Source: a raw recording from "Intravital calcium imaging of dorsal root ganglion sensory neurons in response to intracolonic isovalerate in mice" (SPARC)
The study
The authors image the exposed L6 dorsal root ganglion of live, isoflurane-anaesthetised NaV1.8-GCaMP6s mice, with the spine stabilised, while isovalerate (200 μM) is given into the colon through a rectal catheter. Some mice first receive alosetron, a 5-HT3 receptor antagonist, 10 minutes before isovalerate. Males and females were used.

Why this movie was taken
It is one of many recordings, collected to compare sensory neuron activity with and without alosetron. This mouse is in the alosetron plus isovalerate group. Grey is GCaMP6s in NaV1.8 neurons, brighter when calcium rises. Single confocal view, 495 frames from 0 to about 1003 s (about 2 s apart, although the record states 1 frame per second); 1.66 µm per pixel, field about 850 µm wide. Lightly smoothed, gamma 0.7, one contrast for the whole movie, so brightness cannot be compared between movies. Movement is not corrected, so shifts in position or focus can change brightness. When the enema is given, and which protocol step this file covers, is not recorded. It was not chosen for its content and may be uneventful.

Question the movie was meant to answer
Does the calcium signal of individual L6 sensory neurons change during the recording in an alosetron-group mouse, and if so in which cells and when?

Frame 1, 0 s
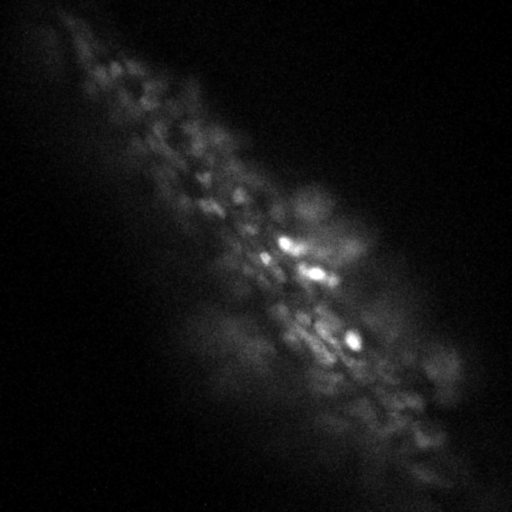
The L6 dorsal root ganglion houses the cell bodies of sensory neurons, each with one axon branch to the periphery and one to the spinal cord; at this level some, in other work fewer than a tenth, supply the distal colon and rectum through the pelvic nerve [PMC6513768]. GCaMP6s is confined to the NaV1.8 lineage, mostly nociceptors. When spikes invade a soma, voltage-gated calcium channels open and GCaMP6s brightens, decaying over seconds. Isovalerate is a microbial branched-chain fatty acid; in other work it activates enterochromaffin cells [PMC13257258], whose serotonin excites 5-HT3 receptors on mucosal afferent endings. Alosetron should block that last step, so the test is whether any neurons still respond.

At the start, most labelled neurons hold a low signal, fitting a mainly quiet ganglion under isoflurane. Dim somata crowd along the ganglion's long axis, with parallel streaks among them that are probably axon bundles; the dark round gaps may be unlabelled neurons or vessels. A few cells stand out: two neighbouring bright clusters mid-ganglion, a smaller soma beside them, and an isolated oval soma about 20 by 30 µm. They could be firing, express more GCaMP6s, or have high resting calcium from injury; one frame cannot separate these. Diffuse patches on both flanks are probably out-of-focus cells.

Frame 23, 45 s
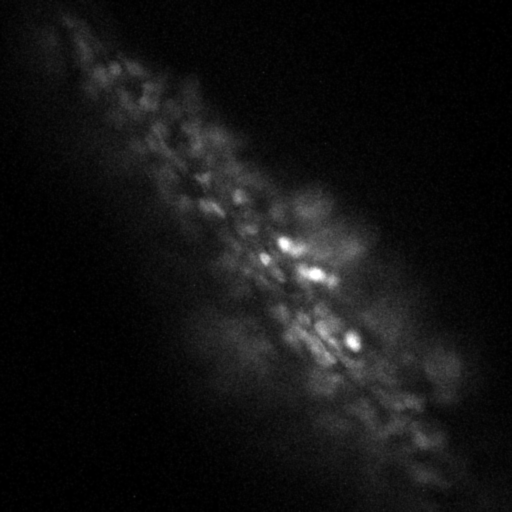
Two NaV1.8 neurons fire briefly while the rest of the ganglion stays quiet. A small soma just beneath the second bright cluster gains almost 90% over its baseline at 8 s and is back by about 14 s. At 28 s a faint, elongated soma in the ganglion's narrow neck rises by about 60% and recovers by about 37 s; I will call it the neck neuron. Each brightens while its neighbours stay level and the tissue hardly moves, so calcium entry during a short spike burst explains them better than a focus shift.

The standout cells behave differently. The small soma beside the clusters holds its signal, and the clusters and oval soma lose only 5 to 7%. A single burst would fade within seconds, so these cells were not simply caught mid-response at the start. High reporter content or a chronically raised resting calcium, perhaps from surgical stress, now seems likelier; very regular firing is possible, and the brightest somata are clipped on this display, hiding small changes.

With the enema time unknown, neither the sparse firing nor the quiet elsewhere can be credited to alosetron.

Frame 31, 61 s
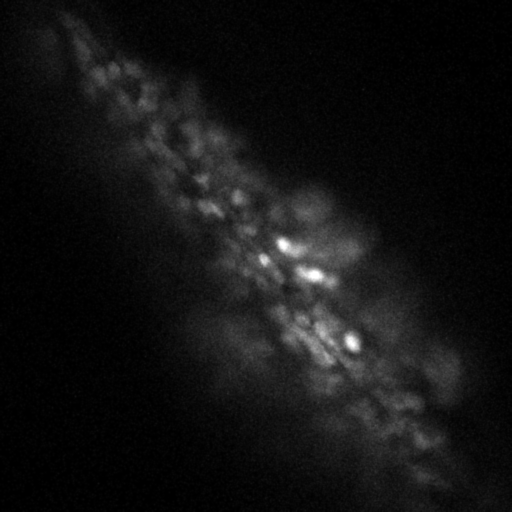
The ganglion is quiet again: from 45 to 61 s no NaV1.8 neuron shows a calcium rise that builds and then decays as a spike burst in the soma should. The soma beneath the second cluster and the neck neuron stay at rest after their earlier transients. The small soma beside the clusters keeps its signal, and the clusters and oval soma slip by only a few per cent, which over a minute favours high reporter content or raised resting calcium over intermittent firing.

The dim somata also stay level. The slight changes in their sharpness by 61 s come with a slow drift of the whole ganglion of about 2 µm, so the tissue settling, rather than a single breath, explains them better than calcium entering many cells together. Isolated spikes could still be missed: in other work a single action potential gives a small somatic GCaMP6s signal that decays with a time constant near 0.7 s [PMC5898788], and frames come about 2 s apart.

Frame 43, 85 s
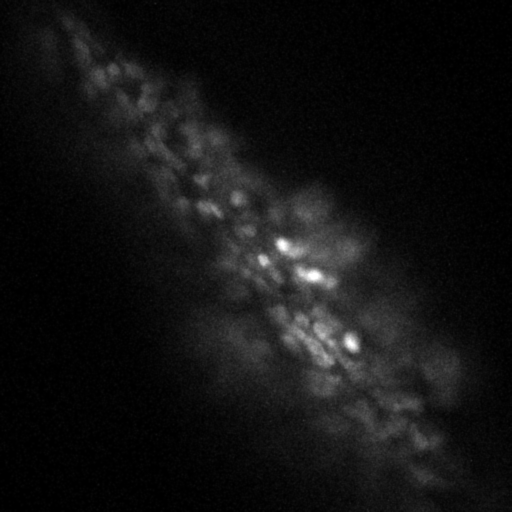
Three NaV1.8 neurons now fire one after another. A small soma close to the tip of the ganglion's narrow end, about 17 µm across, more than triples its signal between 61 and 63 s and is almost at rest by 71 s; I will call it the tip neuron. At 67 s a soma about 60 µm from the steady small soma, away from the clusters, more than doubles and clears by about 75 s; this is the side neuron. The neck neuron then repeats its earlier transient at 77 s. Each rise is confined to one soma and fades in seconds, as a short spike burst would, and the small sizes fit nociceptors.

The steady small soma keeps its signal. The clusters and oval soma lose a few per cent more as the tissue continues to drift slowly, so part of that loss may be focus.

Some of the parallel streaks now look beaded, so they may be rows of small, elongated somata squeezed between fibres, rather than axon bundles alone. The cells are well separated and fire seconds apart, which suggests independent discharge. Whether isovalerate has reached the colon yet is unknown.

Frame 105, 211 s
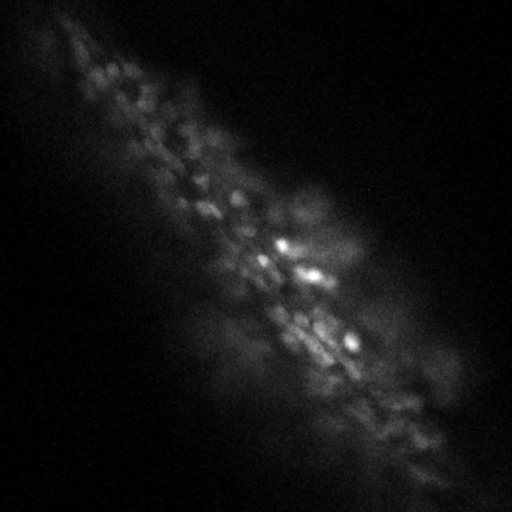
Scattered NaV1.8 neurons keep firing brief bursts, and some repeat. The tip neuron fires at 126 and 191 s, about a minute apart, as it was from its first burst at 63 s. The neck neuron fires at about 154 s and the side neuron at about 142 s. New cells join once: a soma touching the oval soma at 112 s, and one in the narrower half of the ganglion at 179 s. Most of these rises last 4 to 8 s at half height; the one at 179 s lasts about 12 s.

At 211 s an elongated profile just beyond the oval soma brightens by about half. It resembles a fibre, but the rise is confined to a patch about 13 by 27 µm and lasts some 6 s while nearby cells stay level, so this is probably a spindle-shaped soma firing. That supports my reading of the beaded rows as small somata lying among fibres.

The steady small soma stays level, but the oval soma has lost about a fifth of its starting signal, more than the clusters' 10 to 14%. Its resting calcium may be falling, although drift or bleaching could contribute. Nothing yet ties any of this firing to isovalerate or to its block.

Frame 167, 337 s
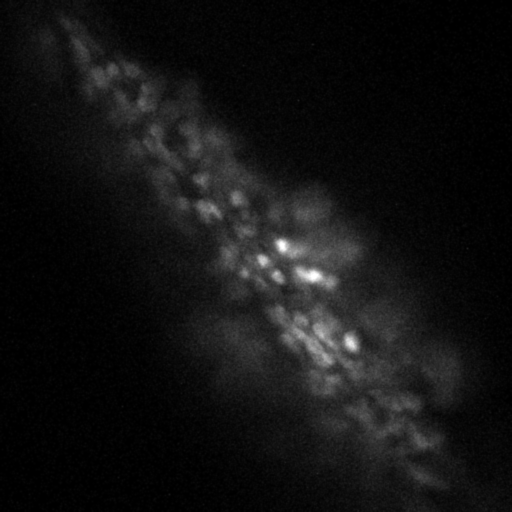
One neuron now fires far more strongly than any so far. A small soma beside the steady small soma, on the side away from the clusters, climbs from about 264 s to a plateau at 268 to 278 s, partly recovers by 290 s, rises again to 298 s and then fades, staying slightly raised at 337 s. I will call it the burst neuron. Its neighbours keep their sharpness, so focus is not the cause. At roughly 18 µm across, it fits a small-diameter nociceptor. The plateau and second rise mean that firing was prolonged and renewed, rather than calcium being cleared slowly after one burst.

Other cells keep their brief bursts: the tip neuron at 248 s, the neck neuron at 213 and 309 s, the side neuron at 284 s, the soma touching the oval soma at 278 s, and one near the far end, once, at 254 s. By 337 s a soma between the steady small soma and the second cluster has brightened, and the side neuron is rising with it.

Spontaneous or injury-related firing, colonic distension, or isovalerate acting without 5-HT3 receptors could each explain this activity; the unknown enema time leaves them unresolved.

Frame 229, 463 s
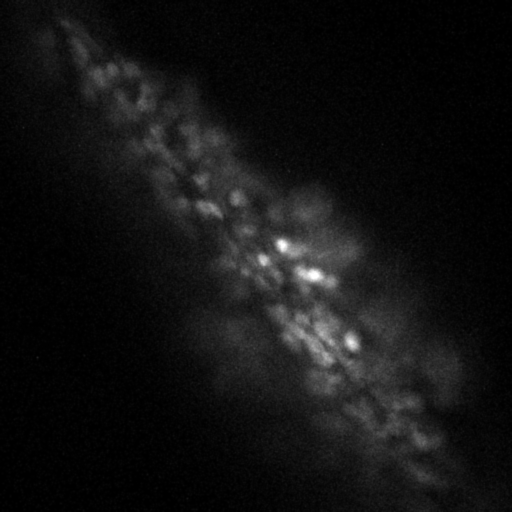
The second strong cell recovers quickly while the repeating neurons carry on. The soma between the steady small soma and the second cluster peaks at 339 s, has lost half its rise by about 343 s and is at rest by 349 s; the steady small soma beside it keeps its signal, so calcium clearance after a brief burst explains the fall. The burst neuron returns close to baseline without firing again.

The tip and side neurons also peak at about 339 s and then clear. The side neuron's fading, broad outline is therefore the end of a transient rather than a focus shift. Three separated cells peaking within a few seconds could share an input, but cells that fire this often will sometimes coincide by chance. The tip neuron fires again at 384 and 437 s and the neck neuron at 372 and 434 s. A soma at the edge of the group beside the oval soma adds small, irregular rises, about 30 to 40% each, through this interval.

The ganglion is thus not at rest: a few neurons discharge repeatedly among a silent majority. Without the enema time, this cannot show whether alosetron limited a response.

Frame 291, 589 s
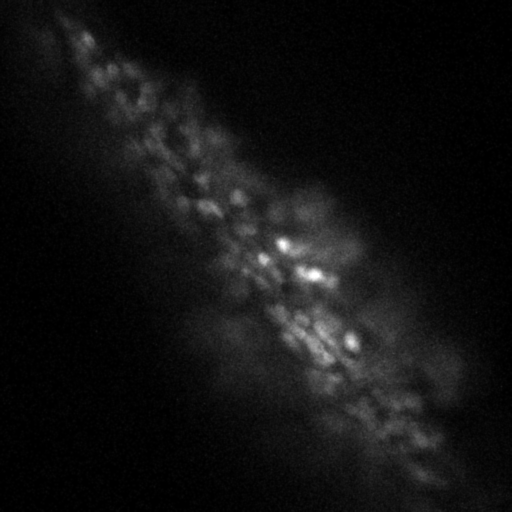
The tip neuron fires at 508 and 589 s, and the rise that stands out at 589 s is at least its ninth burst. Its soma reaches full brightness within about 4 s while the neighbouring somata stay level. Since 63 s it has fired every 45 to 91 s, on average about 66 s apart. The neck neuron, some 165 µm away, keeps a similar average pace, with bursts at about 502 and 556 s, yet the two drift in and out of step. That argues against one shared clock; each cell may have its own slow membrane rhythm, or each may follow a different rhythmic organ, such as the bladder or gut. The movie does not separate these.

The side neuron fires for about 10 s around 489 s, and single short bursts appear in a soma within the oval soma's group at 510 s, in the soma touching the oval soma at 524 s and in the one beneath the second cluster at 540 s. The burst neuron rests throughout.

The clusters and steady small soma hold nearly level, while the oval soma has fallen to about two thirds of its starting signal. Spontaneous discharge and a weak isovalerate response that escapes alosetron both remain possible.

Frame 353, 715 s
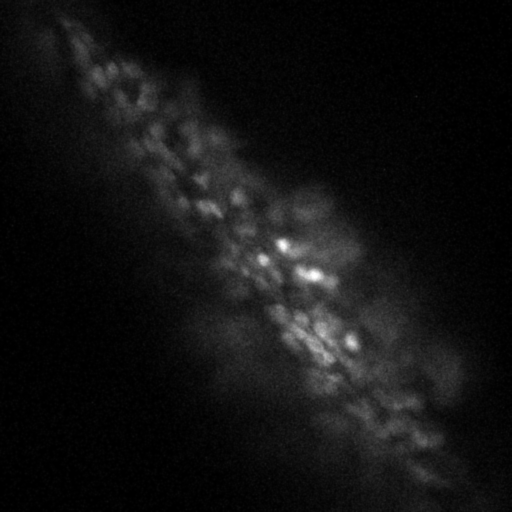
More neurons fire in this interval than in any earlier one of similar length. The tip neuron clears its 589 s burst within about 10 s and fires again at 650 and 707 s; the neck neuron fires at 627 and 688 s and the side neuron at 611 s. The burst neuron fires clearly for the second time: it rises within 4 s to about three times its resting signal at 623 s, stays high to about 629 s and is near rest by 640 s. The elongated cell beyond the oval soma repeats at 615 s, and the soma between the steady small soma and the second cluster repeats at 682 s, close to a rise in an elongated soma at the near edge of the oval soma's group.

Two cells begin to respond almost together. A small soma between the second cluster and the oval soma's group climbs to a peak at 656 s, and a blurred, larger soma near the end opposite the tip peaks at 660 s, about 320 µm away.

The crowding could reflect a change in gut or bladder input, including the enema, but with irregular firing in many cells, chance grouping is also possible. The oval soma keeps dimming while the steady small soma does not.

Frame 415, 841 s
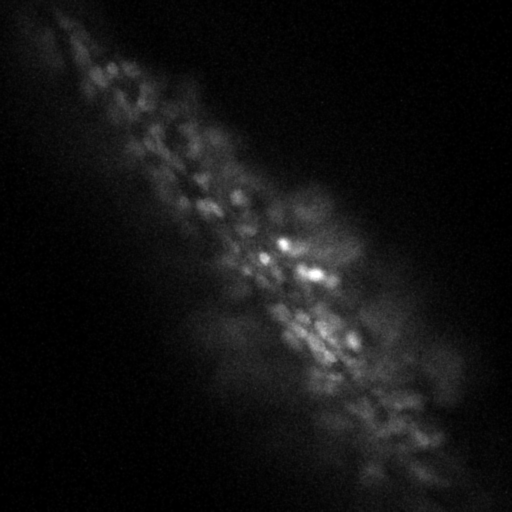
The far-end neuron, opposite the narrow tip, moves from brief to sustained firing. It flashes at 782 s, almost tripling its signal and recovering within 10 s, then rises again at 822 s and stays raised through 841 s. A plateau of about 20 s means that spikes keep arriving, since GCaMP6s would otherwise fade. Its soft outline suggests that it lies off the focal plane. The small soma below the second cluster, 320 µm away, also rises from 812 s and peaks at 824 s, so these two active periods overlap for a second time.

Other cells fire briefly: the neck neuron at 725 and 778 s, the tip neuron at 757 s, the elongated soma at the near edge of the oval soma's group at 763 s, another soma inside that group at 776 s, the side neuron at 802 s and the soma touching the oval soma at 822 s. Each lasts about 4 to 8 s while its neighbours stay level, so these are calcium transients rather than movement.

The clusters and steady small soma hold level, but the oval soma is now little more than half as bright as at the start. Spontaneous firing and a weak isovalerate response through a 5-HT3-independent route remain indistinguishable.

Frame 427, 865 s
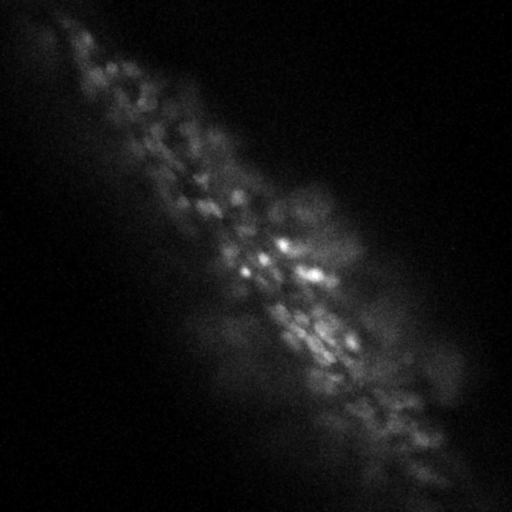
The burst neuron fires again, in two steps. Its small soma beside the steady small soma brightens at 851 to 853 s, falls back to baseline by 861 s, then rises more strongly at 865 s. The steady soma next to it barely changes, so repeated calcium entry explains this better than focus. Clearance within about 8 s shows that this soma can remove calcium quickly, which confirms that its long response near 274 s was continued firing.

The far-end neuron reaches its highest plateau level at about 851 s and then fades, though not fully, by 865 s. The small soma below the second cluster peaks at 855 s and recovers over the same seconds. This is the third time the two have been active together, about 320 µm apart, so a shared input is becoming plausible.

The tip and neck neurons both peak at 863 s, although they usually fire out of step, and the side neuron starts to rise at 865 s. These are further bursts in cells that have repeated since early in the recording. Shared input and chance overlap are both possible for them, and intermittent spontaneous firing and a residual response to isovalerate remain unresolved.

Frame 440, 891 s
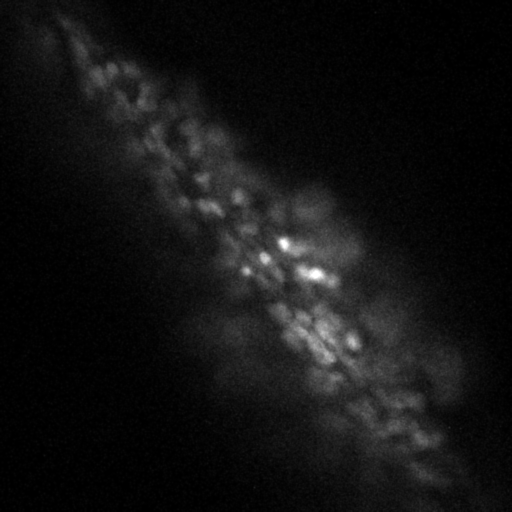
The burst neuron prolongs its second step before recovering: its small soma climbs from 865 s to a peak around 875 s, stays high to about 883 s, then loses half of its rise or more by 891 s. A plateau followed by a fall over roughly 8 s suggests that firing held calcium up and then slowed or stopped, letting clearance take over. The adjacent steady small soma barely changes, so focus is not the cause.

The other recent events end sooner. The tip neuron clears its 863 s burst by about 871 s. The side neuron peaks at 867 s and recovers within about 8 s, a transient of the same form as its earlier ones, so its change of outline does not call for a focus shift. The far-end neuron and the small soma below the second cluster are back at rest by about 873 s.

The overlap thus ends with each cell recovering on its own schedule and no new neuron clearly recruited. That fits mostly independent bursting, with the far-end pair as the likeliest case of shared input. Residual isovalerate drive remains possible for any of them.

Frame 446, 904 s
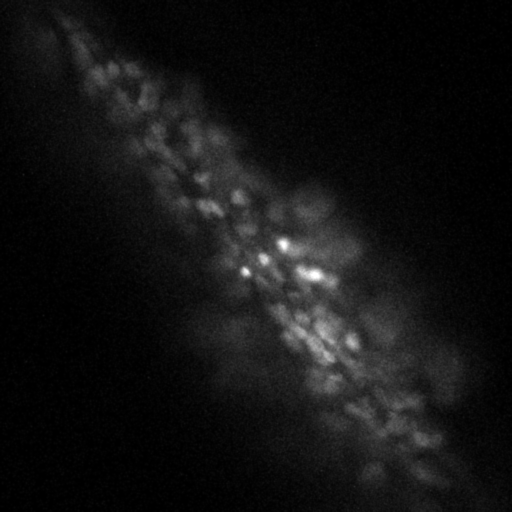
Three neurons brighten within a few seconds. The burst neuron keeps clearing calcium until about 897 s, begins to recover at 899 s and is brighter at 904 s than its own level at 891 s, while the steady small soma beside it hardly changes. This is its third rise in under a minute, after only two burst periods in the preceding 850 s, near 274 and 623 s, so it has probably become more excitable or is receiving stronger drive.

The far-end neuron and the small soma below the second cluster both jump between 899 and 901 s and are still raised at 904 s. They lie about 320 µm apart, and cells between them stay level, so calcium entry explains the rises better than focus. This is the fourth time the pair has been active together. Repeated pairing is hard to explain by chance, and suggests that both receive input from one source, such as neighbouring fields in one organ; electrical or chemical coupling over that distance seems less likely.

The burst neuron's own timing has not matched theirs in most earlier episodes, so its overlap here may be coincidence. None of this reveals whether alosetron is acting.

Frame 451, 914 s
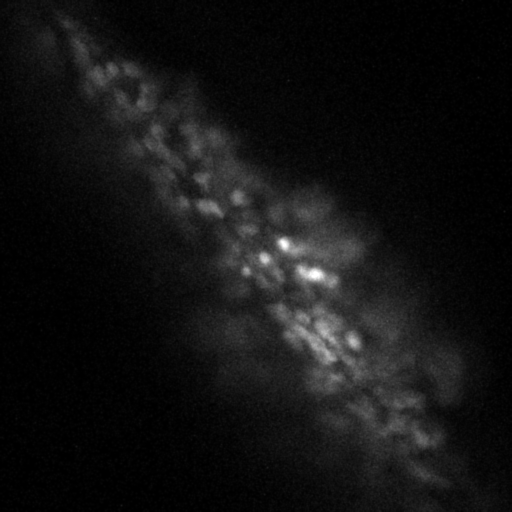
All three recently active neurons stop responding and clear calcium over nearly the same few seconds. The burst neuron is at its brightest at 904 s, loses most of its rise by 910 s and is a weak spot by 914 s, while the steady small soma beside it barely changes. Without the plateau of its previous burst, this event fits a shorter volley of spikes followed by prompt clearance.

The far-end neuron fades from 901 s and is almost gone by about 912 s, and the small soma below the second cluster recovers by 910 s. Matching onset and recovery in these two cells again favours a brief shared input, perhaps from a gut or bladder movement, although nothing here identifies the source.

A broad, out-of-focus patch on the flank beyond the oval soma dims slightly, while another beside the clusters brightens. Opposite changes in the two could be deeper cells changing independently, or a small tilt of the tissue. No sharp new neuron is clearly recruited, and alosetron's effect remains unresolved.

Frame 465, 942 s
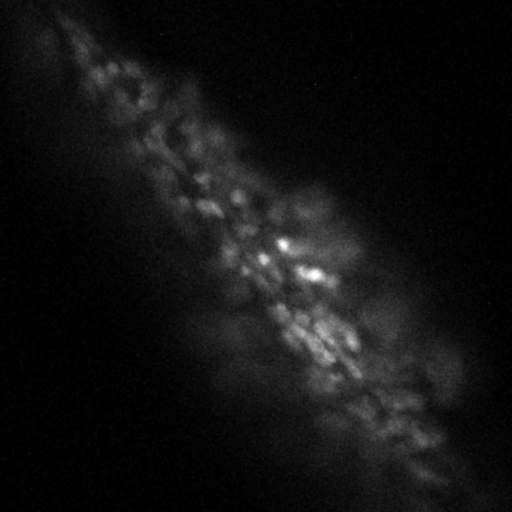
Several cells fire together at 942 s, after a quieter half minute. The burst neuron settles towards baseline, and the far-end neuron and its partner stay at rest. At about 926 s a deep, diffuse patch beyond the oval soma brightens within a few seconds and then slowly declines, probably an out-of-focus neuron responding.

At 942 s the side neuron doubles its signal, the elongated cell beyond the oval soma brightens as it did at 211 and 615 s, and a soma on the oval soma's inner side brightens so that the two seem to merge. A focal shift would explain the merging alone, but two of these cells have fired separately before, each rise is confined to one cell, and the steady small soma and clusters stay level. Calcium entry in individual neurons is therefore likelier.

Such a cluster could mark a shared input, for instance a gut contraction. Yet these cells have usually fired apart, and with so many repeating neurons an occasional coincidence is expected, so one event does not establish it. Alosetron's effect remains unresolved.

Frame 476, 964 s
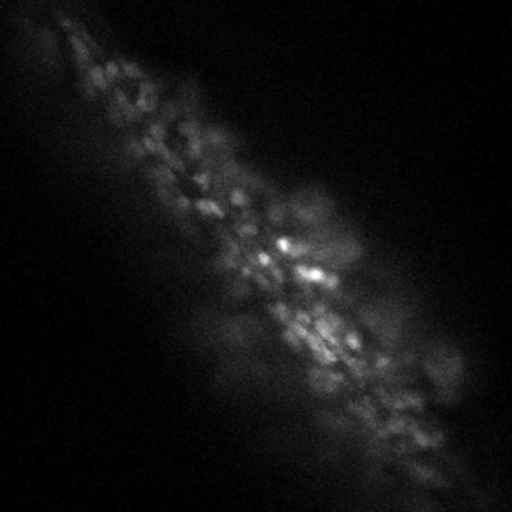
The cells that fired together at 942 s recover, and a new one begins. The side neuron, the elongated cell beyond the oval soma and the soma on its inner side all lose their signal by about 948 to 950 s, so the oval soma stands alone again. A return over a few seconds fits calcium clearance after brief bursts. The tip neuron adds a burst at 944 s and the neck neuron one at about 944 to 956 s, extending that activity by a few seconds.

About 60 µm beyond the oval soma, toward the end opposite the narrow tip, a small soma roughly 17 µm across then starts to rise. It lifts off baseline at about 956 to 958 s and is twice its resting level by 964 s, while the oval soma and other neighbours keep their shape. It rises more slowly than the other cells do, suggesting gradually increasing firing. It has shown no earlier transient.

A deep patch farther along the same flank also brightens from about 940 s and is still raised at 964 s; this may be a sustained response in an out-of-focus neuron or a change of depth. The burst neuron stays weak, and alosetron's effect remains unresolved.

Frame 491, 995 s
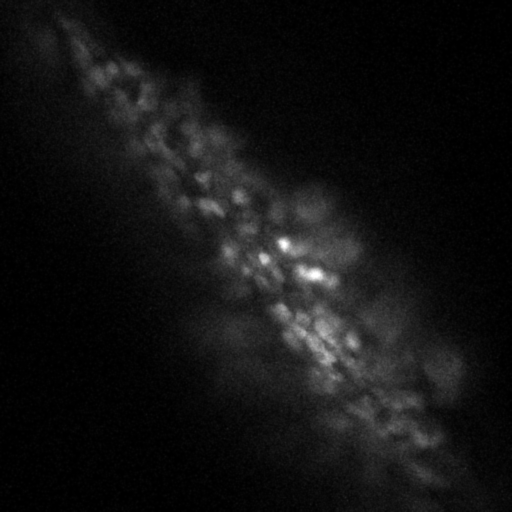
The newly active neuron beyond the oval soma completes its response: it peaks at about 971 s at over three times its resting level, then falls with smaller rebounds near 977 and 983 s and is at baseline by about 989 s. The rebounds suggest several volleys of spikes, rather than one burst decaying passively. The oval soma next to it shows no matching change, so focus is not the cause. Another soma about 85 µm away rises modestly around 977 s, overlapping it.

More cells fire as the interval ends. The far-end neuron brightens at 989 s, this time with little change in its partner, and a soma some 130 µm beyond the oval soma doubles at 991 s for about 6 s. At 995 s the side neuron rises sharply; it has fired this way repeatedly, including at 942 s. The elongated soma at the near edge of the oval soma's group has been climbing since about 987 s, and a second soma in that group brightens at 995 s. The steady small soma stays level through these rises.

The burst neuron stays weak, so firing passes among individual cells; alosetron's effect remains unresolved.

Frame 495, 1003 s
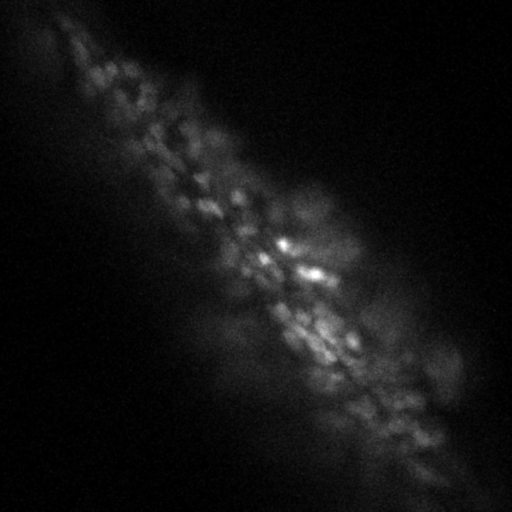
The side neuron completes at least its tenth transient: it is bright at 995 to 997 s, has lost most of its rise by 1001 s and is a dim, broad profile at 1003 s. The steady soma nearby keeps its signal and the tissue barely moves, so calcium clearance after a short spike burst explains the fall. The second soma in the oval soma's group also recovers, while the elongated one at its near edge stays modestly raised, so that cell may still be firing when the recording ends. The burst neuron stays weak.

The recording thus ends with a mostly silent ganglion in which about two dozen scattered NaV1.8 neurons fired, some once and a few repeatedly. The tip and neck neurons burst about once a minute from the first minute or so, which looks like ongoing activity rather than an answer to one stimulus. The clusters have kept most of their signal, but the oval soma has lost over half of its own, as if its resting calcium or sustained firing had declined. Without the enema time or a comparison without alosetron, spontaneous firing and residual isovalerate drive cannot be separated.

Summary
L6 ganglion somata report spikes through calcium entering via voltage-gated channels, which brightens GCaMP6s in the NaV1.8 lineage until calcium is cleared. Most labelled somata stay quiet, but about two dozen scattered sites show brief transients, roughly 90 in all, from 8 s to the end. Three cells repeat throughout: the tip neuron (14 bursts from 63 s), the neck neuron (15 from 28 s), each about once a minute, and the side neuron (10 from 67 s). The burst neuron, beside the steady small soma, fires longest: 264-305, 619-629, 849-855, 863-889 and 899-910 s. A far-end neuron and a small soma below the second cluster begin at about 644-662 s and are active together again at 812-860 and 901-910 s. Others fire once or a few times, such as the cell between the steady small soma and second cluster (339 and 682 s) and one beyond the oval soma (958-987 s). Most events last about 4 to 8 s at half height, fitting brief spike bursts; plateaus need continued firing. The steady small soma stays level, and the oval soma loses over half its signal.

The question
Yes for whether, which and when: individual neurons change, as listed above. The rises are confined to single somata, recur in place, and no comparable downward events occur, so movement or focus does not explain them. What drives them is unanswered. Repeated firing was present from the first minute or so, without a clear baseline to silent step. Events are somewhat denser at 600-700 s and after 900 s, but firing across all cells is not more coincident than shifted traces would give. The movie cannot show whether isovalerate evoked any of it or alosetron reduced it: enema time, colonic identity and a baseline are missing. Two other females, one given isovalerate alone and one alosetron plus isovalerate, also contain repeating cells, more in the former, but contrast differs and single animals cannot show a drug effect.

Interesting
1. The tip and neck neurons burst about every 66 s, with intervals of roughly 40 to 105 s, yet are not locked to each other. Each may have its own slow membrane rhythm, or follow a rhythmic organ such as bladder or gut. I am confident of the bursts, not their cause. Blocking the nerve with lidocaine, which silenced incoming spontaneous firing in other work [PMC11017743], would test whether the rhythm comes from the periphery; bladder and colonic pressure recording would test the organ.

2. The far-end neuron and the soma below the second cluster, about 320 µm apart, share active periods near 656-662, 812-860 and 901-910 s. Their traces match much better than time-shifted ones, even without the long middle episode. Shared input from one organ is my best guess; the far-end cell also fires without its partner (782, 989 s). Controlled colonic distension and retrograde labelling would test it.

3. The oval soma dims steadily by over half while the steady small soma does not, and its outline does not broaden after the first few minutes, which argues against simple defocus. Raised resting calcium may be recovering, or sustained firing slowing; bleaching is less likely to pick out one cell but is not excluded. Z-stacks with a calcium-insensitive reference fluorophore would test it.

